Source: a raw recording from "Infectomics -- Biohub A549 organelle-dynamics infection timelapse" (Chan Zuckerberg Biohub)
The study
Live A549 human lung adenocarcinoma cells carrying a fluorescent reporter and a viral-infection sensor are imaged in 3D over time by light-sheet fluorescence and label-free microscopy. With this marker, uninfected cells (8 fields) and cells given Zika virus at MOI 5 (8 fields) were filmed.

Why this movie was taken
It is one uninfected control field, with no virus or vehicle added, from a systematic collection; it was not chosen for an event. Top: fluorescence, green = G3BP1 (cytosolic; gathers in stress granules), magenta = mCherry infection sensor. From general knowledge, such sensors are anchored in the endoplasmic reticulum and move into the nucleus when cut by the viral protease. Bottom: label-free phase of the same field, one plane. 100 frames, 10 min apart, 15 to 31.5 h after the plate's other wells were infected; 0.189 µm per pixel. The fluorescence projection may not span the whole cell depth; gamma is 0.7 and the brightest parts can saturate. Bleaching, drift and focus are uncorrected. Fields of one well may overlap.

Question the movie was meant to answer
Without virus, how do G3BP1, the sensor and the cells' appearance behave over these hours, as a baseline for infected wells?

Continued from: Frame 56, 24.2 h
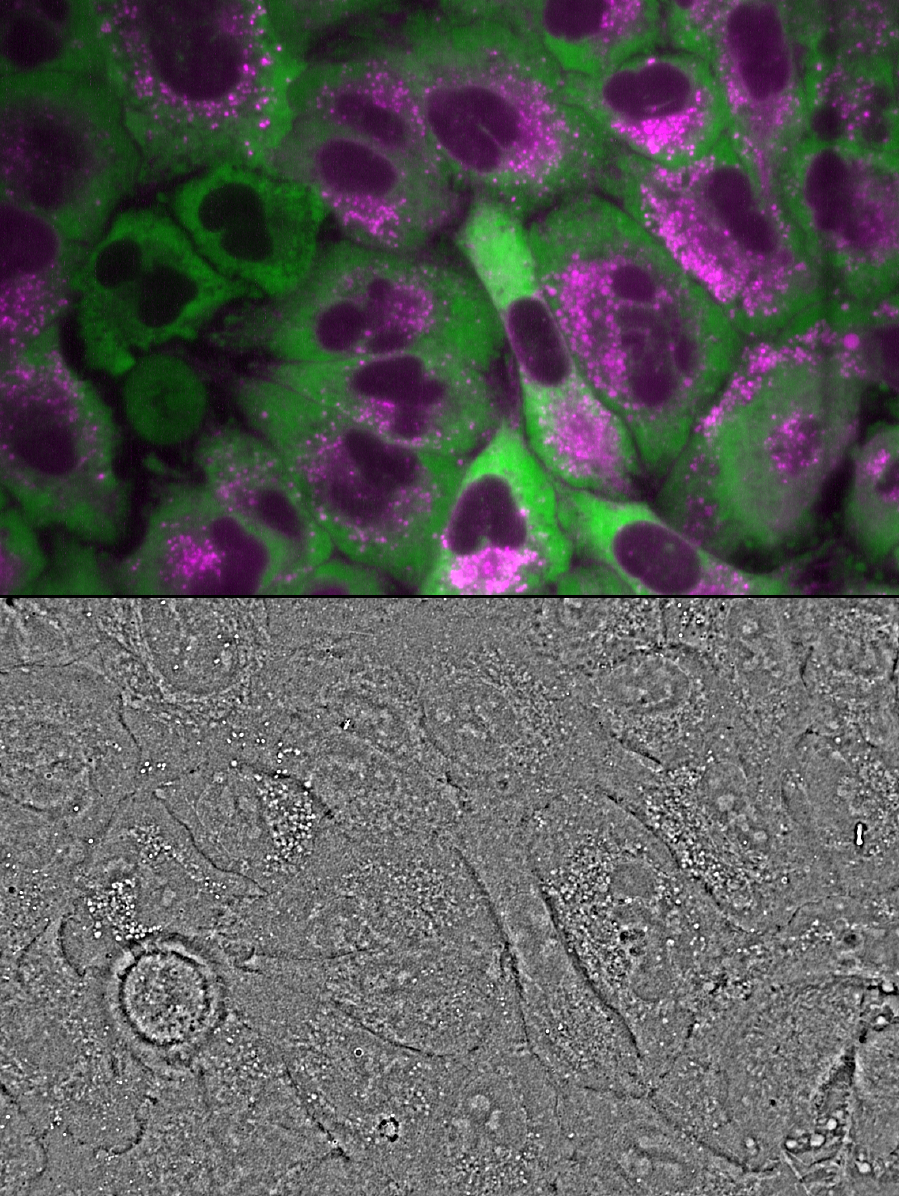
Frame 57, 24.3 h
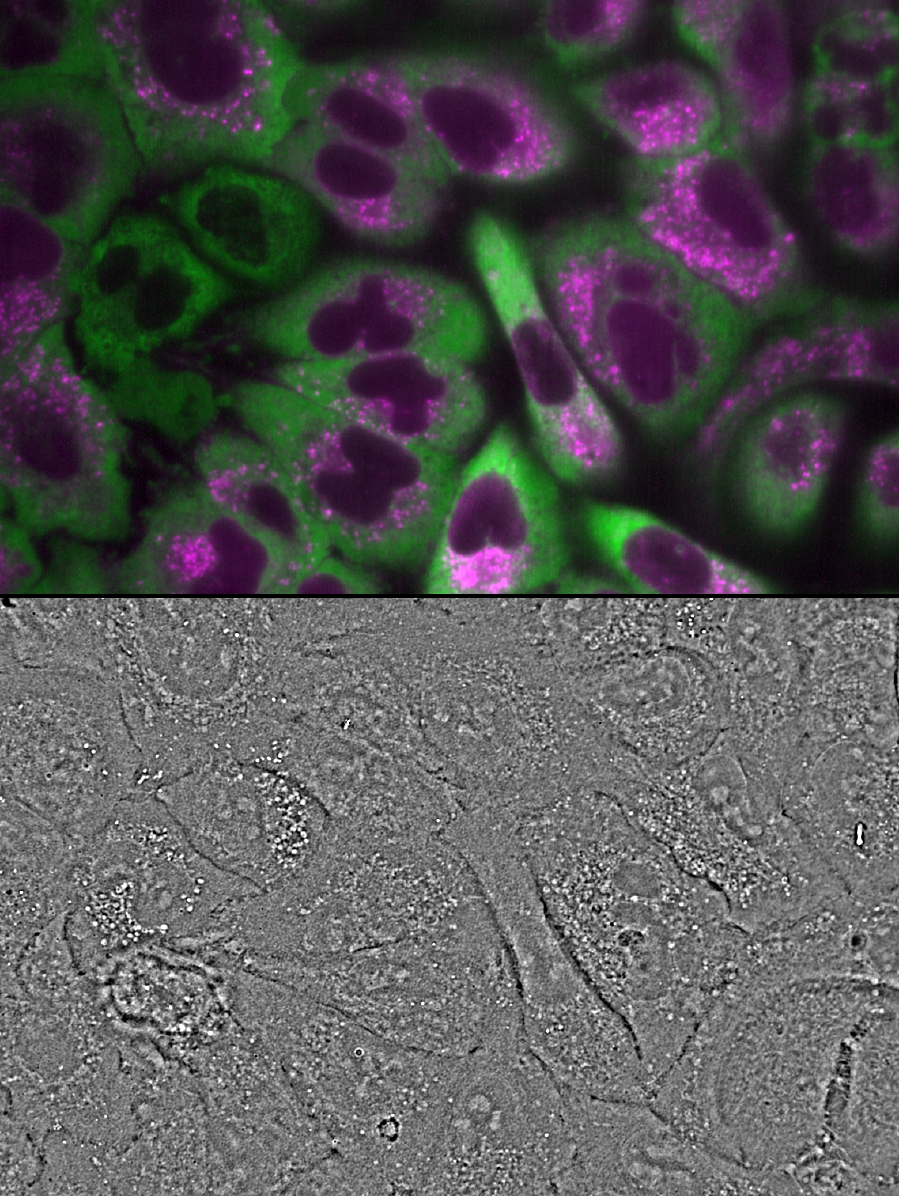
The sensor-poor cell is probably leaving its rounded state. Its smooth sphere has become a broader, irregular body with a ruffled phase outline, and its G3BP1 now forms an uneven patch. This timing fits cytokinesis and respreading, but neither a furrow nor two nuclei are resolved, so failed division or death remains possible.

The large right-hand cell's daughters continue settling after cytokinesis. The rounded bodies along their border shrink to a narrow ridge, as expected if blebs are being reabsorbed. In the left daughter, puncta surround a dim G3BP1 exclusion, probably its re-forming nucleus.

The apparent gaps on the right come from a higher fluorescence plane; phase still shows a continuous sheet. That plane reveals the central multilobed cell's nucleus as one large oval with a side lobe and a small neighbour, so some earlier "separate" lobes were probably folds on its underside. The dark phase body persists although its sensor signal has left view. G3BP1 remains diffuse.

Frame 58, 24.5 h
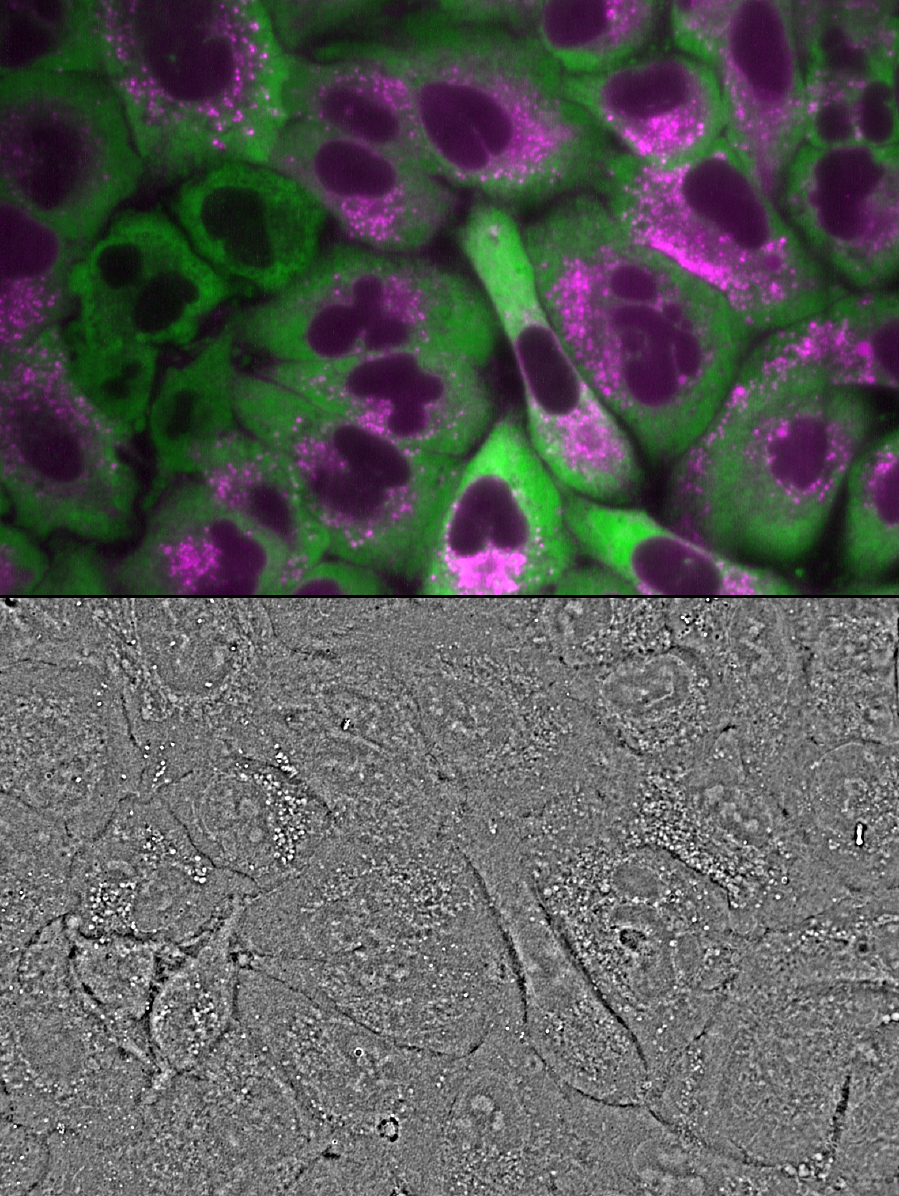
The sensor-poor cell has completed cytokinesis, which rules out the failed division or death I left open. Two angular daughters now occupy the mother's place, each with its own phase outline. They are already spreading, about 40 minutes after the mother's nuclear boundary disappeared. Small, irregular G3BP1 exclusions in both probably mark re-forming nuclei, and neither shows evident sensor. Both sensor-poor neighbours have now divided, so this phenotype is compatible with normal cycling.

The large right-hand cell's left daughter now has a well-bounded nucleus ringed by sensor puncta, consistent with a resealed envelope importing protein. The ridge along its border with its sister shrinks further, fitting continued bleb reabsorption and flattening.

With fluorescence focus lower again, G3BP1 is continuous across the right side and the large sensor spot reappears, so neither was lost. The central multilobed nucleus again shows furrows and side lobes, supporting folds on its underside. G3BP1 remains diffuse, without clear stress granules.

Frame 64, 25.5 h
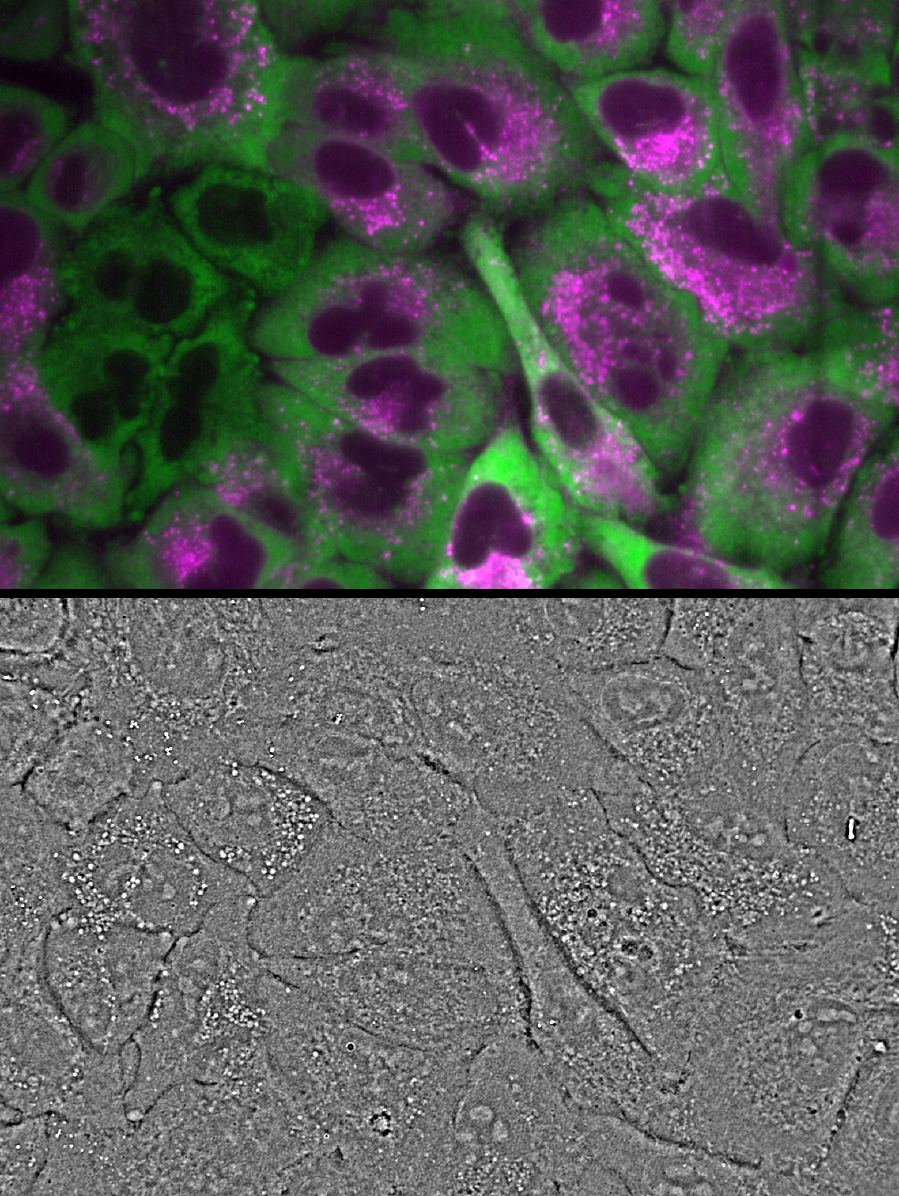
Another single-nucleus cell, at the left edge of the sheet, completes mitosis. Still flat in phase at 24.7 h, it is a large sphere ten minutes later and stays rounded through 25.2 h. By 25.3 h it has become smaller rounded lobes, consistent with cytokinesis, and by 25.5 h two daughters are flattening around separate G3BP1 exclusions. Faint sensor signal over both new nuclei again fits a small virus-independent nuclear pool.

The newest sensor-poor daughters lose their strong phase outlines and spread to close the gaps. From 24.8 h their nuclei are lobed, paired or elongated, so this lineage again rebuilds irregular nuclei, probably through incomplete gathering of chromosomes before envelope reassembly.

The large right-hand cell's left daughter enlarges its nucleus and shifts it toward its sister, leaving many puncta on the opposite side. The first bright pair's upper daughter, which stayed beside the multilobed neighbour when its elongated sister slid away, is now itself spindle-shaped: its trailing end thins as its nucleus moves away and its puncta-bearing end broadens, consistent with rear retraction during migration. G3BP1 remains diffuse, without clear stress granules.

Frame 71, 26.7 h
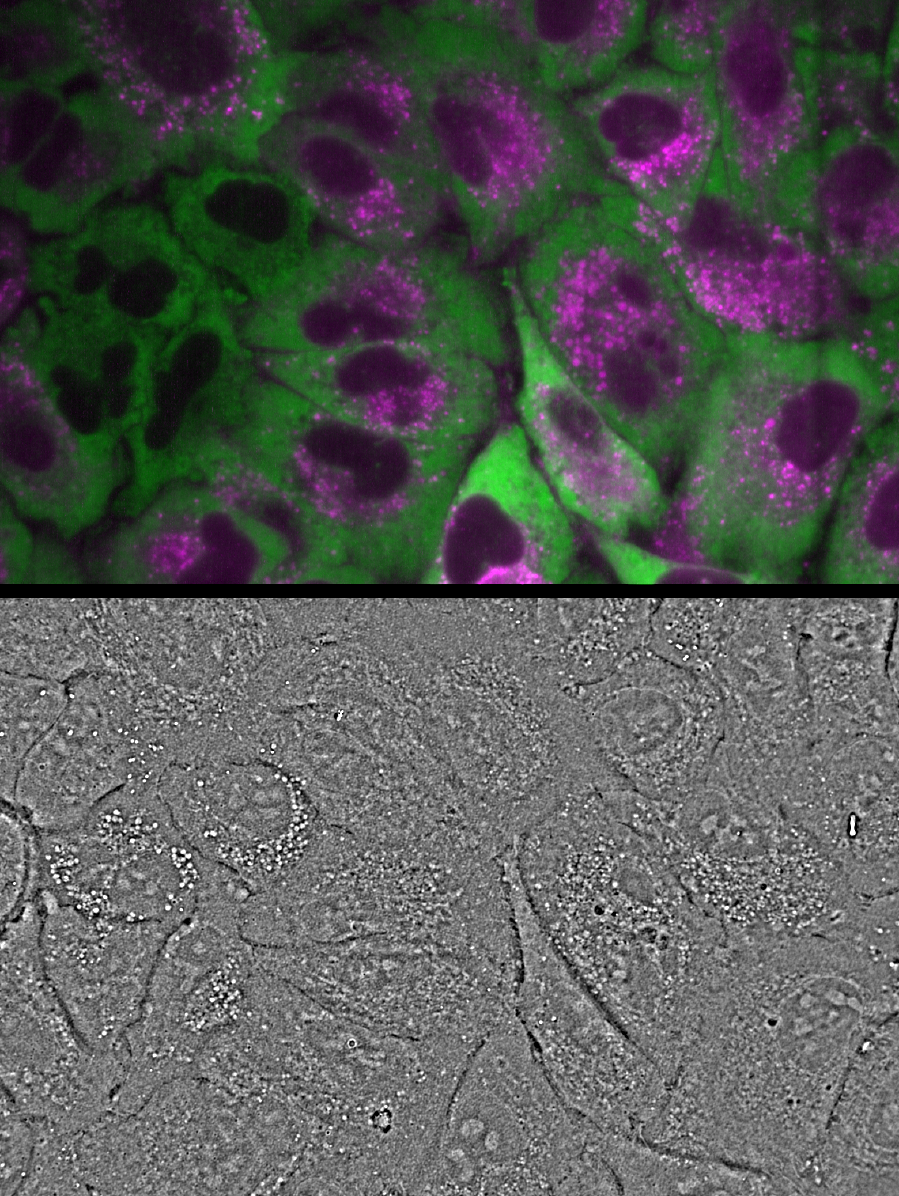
The spindle-shaped upper daughter of the first bright pair is pulling in its trailing process, mostly between 25.7 and 26.0 h. The blunt tail shortens to a thin tip while the nucleus and broad puncta-bearing end hardly advance. Loss of rear adhesion with actomyosin contraction is probable, so the cell is becoming compact more than migrating. Its nuclear exclusion looks paler, perhaps because thicker cytoplasm lies over it, although focus has also shifted.

The newest left-edge daughters are back in interphase: their nuclei are now larger, clearer G3BP1 exclusions on either side of a thin shared border. Just below, another cell at the field edge has gained a strong, rounded phase outline and lost its large nuclear exclusion, suggesting mitotic entry; death remains possible because most of it is out of view.

The sensor-poor daughters keep paired or lobed nuclei about two hours after the last division, so these shapes outlast nuclear reassembly. G3BP1 remains diffuse, without clear stress granules.

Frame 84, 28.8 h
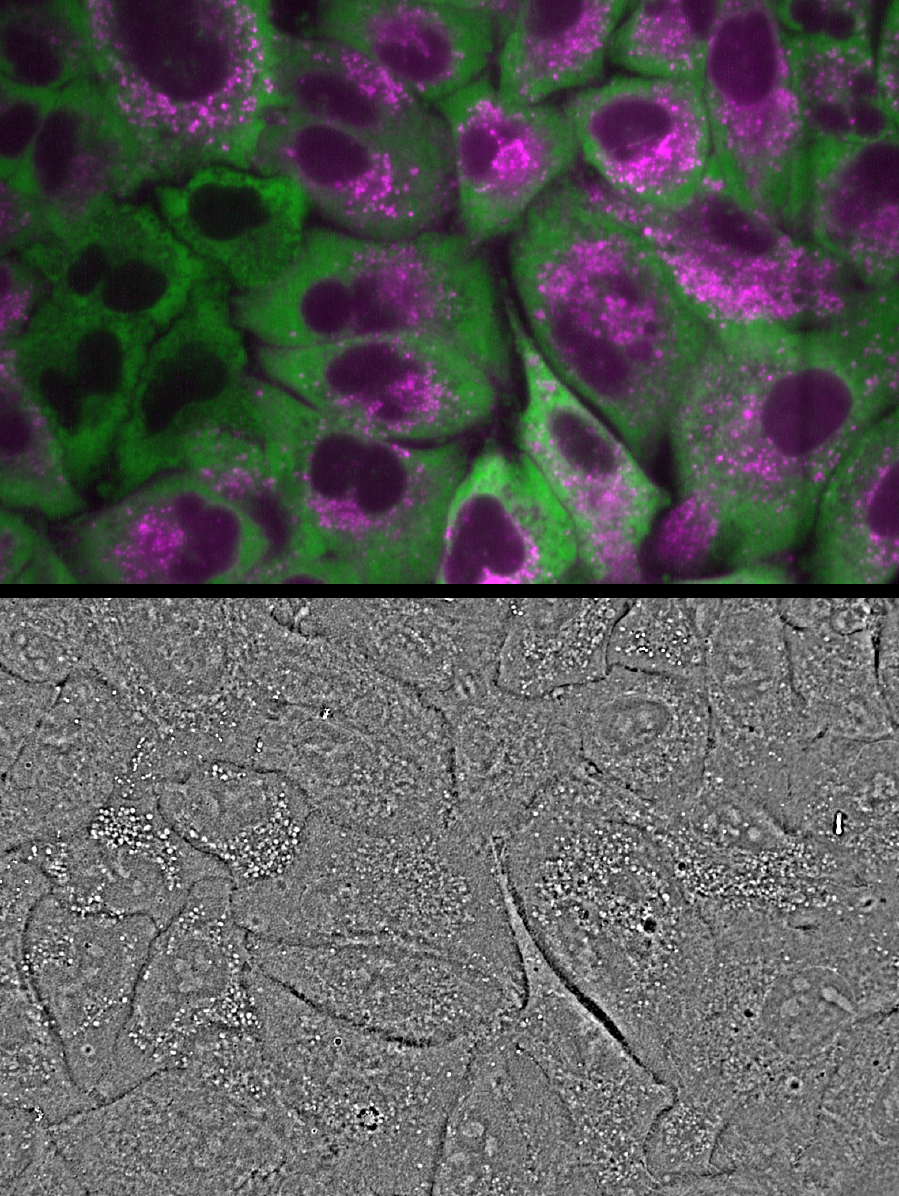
A sensor-rich single-nucleus cell near the top centre completes mitosis. It is still flat around its nucleus at 27.8 h; ten minutes later the G3BP1 exclusion has broken up and the edges are pulling in, consistent with envelope breakdown. By 28.2 h it is a large sphere with an oblique, bar-like exclusion between two groups of puncta, probably the chromosome plate, and a dark gap and retraction strands lie beneath it, as expected from mitotic contraction and weakened adhesion. At 28.3 h it is already two ruffled bodies, about 20 minutes after its nuclear boundary disappeared. By 28.8 h two flattened daughters have closed most of the gap, each with a clear G3BP1-excluding nucleus. The lower daughter packs its puncta against one side of its nucleus, probably by dynein-driven gathering toward the centrosome.

The spindle-shaped bright cell's puncta-bearing end now reaches the bottom of the field and its nucleus has moved about 5 µm the same way, so migration looks more likely than my earlier compaction reading. Its bright neighbour, meanwhile, pulls a pointed tip back into a blunt end.

The rounded left-edge cell lost its strong outline by 27.3 h; this fits respreading after division, but daughters are unresolved. One sensor-poor daughter disperses its granule cluster. G3BP1 remains diffuse.

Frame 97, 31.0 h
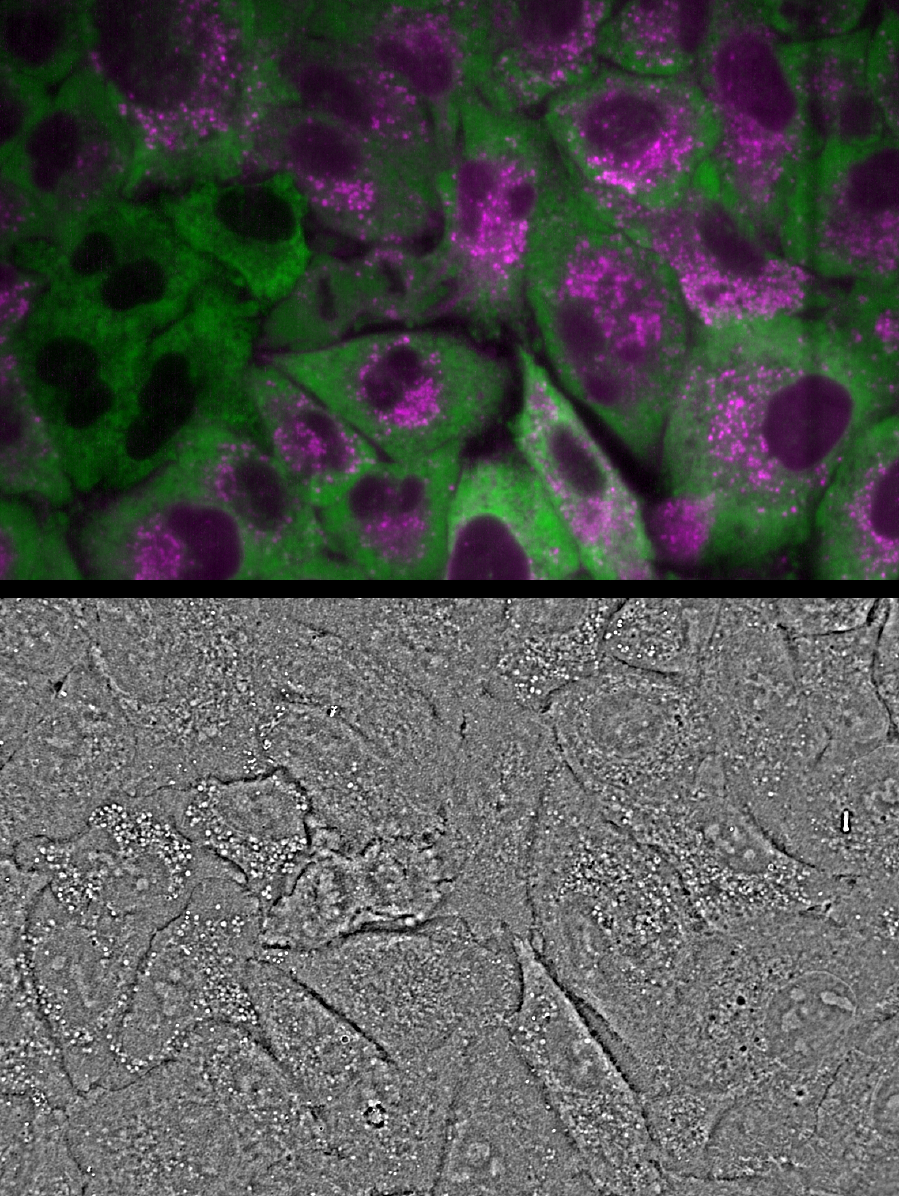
Two central cells with lobed nuclei, on either side of a third that stays flat, enter mitosis, so an irregular nucleus does not stop these cells cycling. The lower one replaces its large nuclear exclusion with a small central one and is a sphere by 29.2 h, its puncta ringing the probable chromosomes. At 29.5 h it is two irregular lobes with separate elongated exclusions; by 30.0 h its daughters are flat, with puncta in both. The right daughter's nucleus becomes lobed or paired by 31.0 h, the left's stays compact, so the irregularity may be rebuilt in only some daughters.

The upper cell still holds its lobed nucleus at 30.3 h; ten minutes later that exclusion has largely filled with G3BP1 and the edges have drawn in, and by 30.7 h it is a strongly outlined ovoid. Now it is a ruffled, lobed body with two elongated exclusions, probably separated chromosome masses during cytokinesis, about 30 minutes after envelope breakdown.

G3BP1 dims in both rounded cells but recovers in the completed pair, fitting altered cell geometry rather than protein loss. The sensor-poor daughters keep paired or lobed nuclei more than six hours after the last of those divisions. G3BP1 still forms no clear granules.

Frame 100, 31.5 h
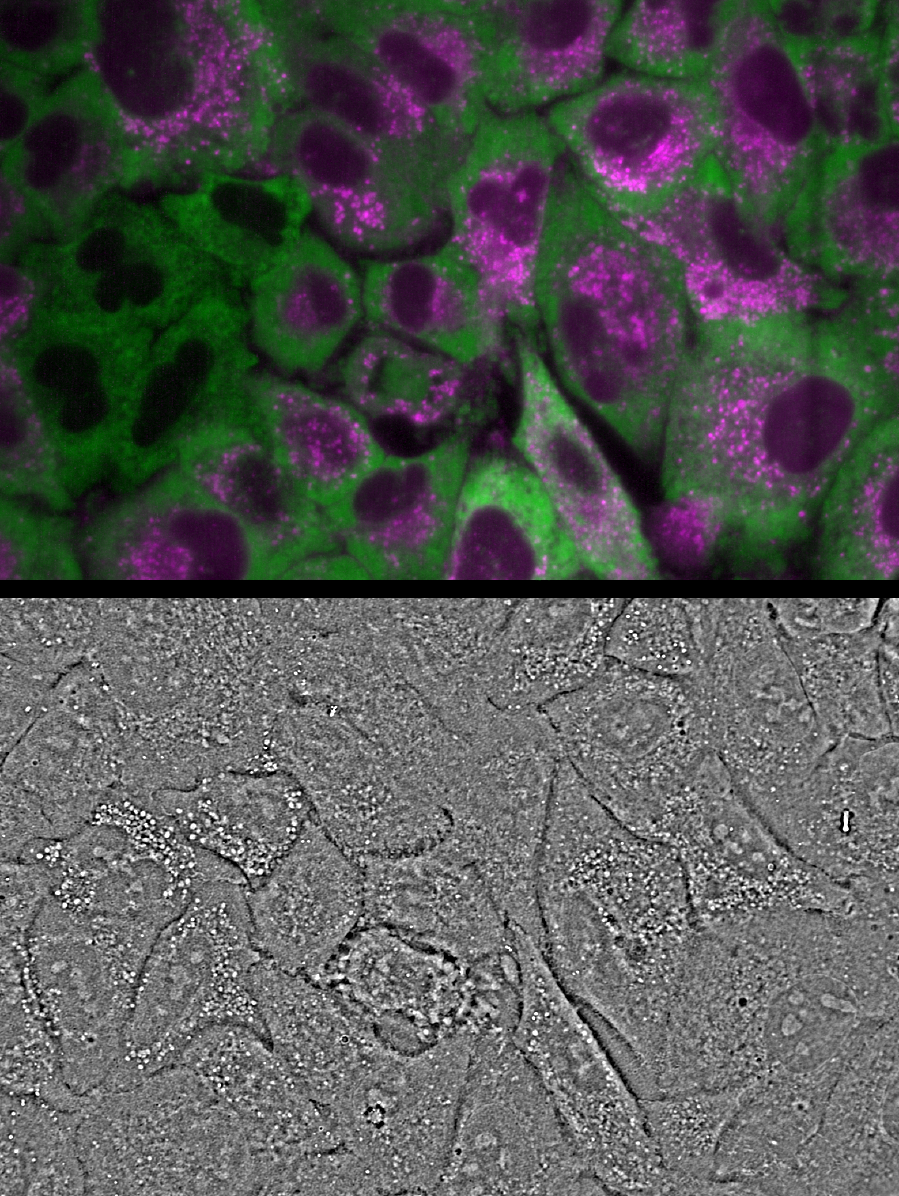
The pair above completes its division, confirming the 31.0 h cytokinesis reading. By 31.2 h it is two compact daughters with narrow nuclear exclusions; these broaden as G3BP1 brightens and the daughters flatten. Each keeps its puncta mainly on the nuclear side away from its sister, a mirror arrangement that suggests puncta follow the spindle poles and then the centrosomes.

The flat cell just below, still holding a bounded, lobed nucleus at 31.0 h, enters mitosis. Ten minutes later it is a sphere with nuclear G3BP1 exclusion lost and retraction fibres at its side. Now it is ruffled and blebbing, with puncta outside two opposed bar-like exclusions, probably chromosome masses separating in anaphase, less than 30 minutes after envelope breakdown. It is the undivided cell that lay between the two mothers, not a daughter dividing again.

The baseline therefore ends with active, often irregular cycling, mostly cytoplasmic sensor with a faint nuclear pool, and diffuse G3BP1 without clear stress granules.

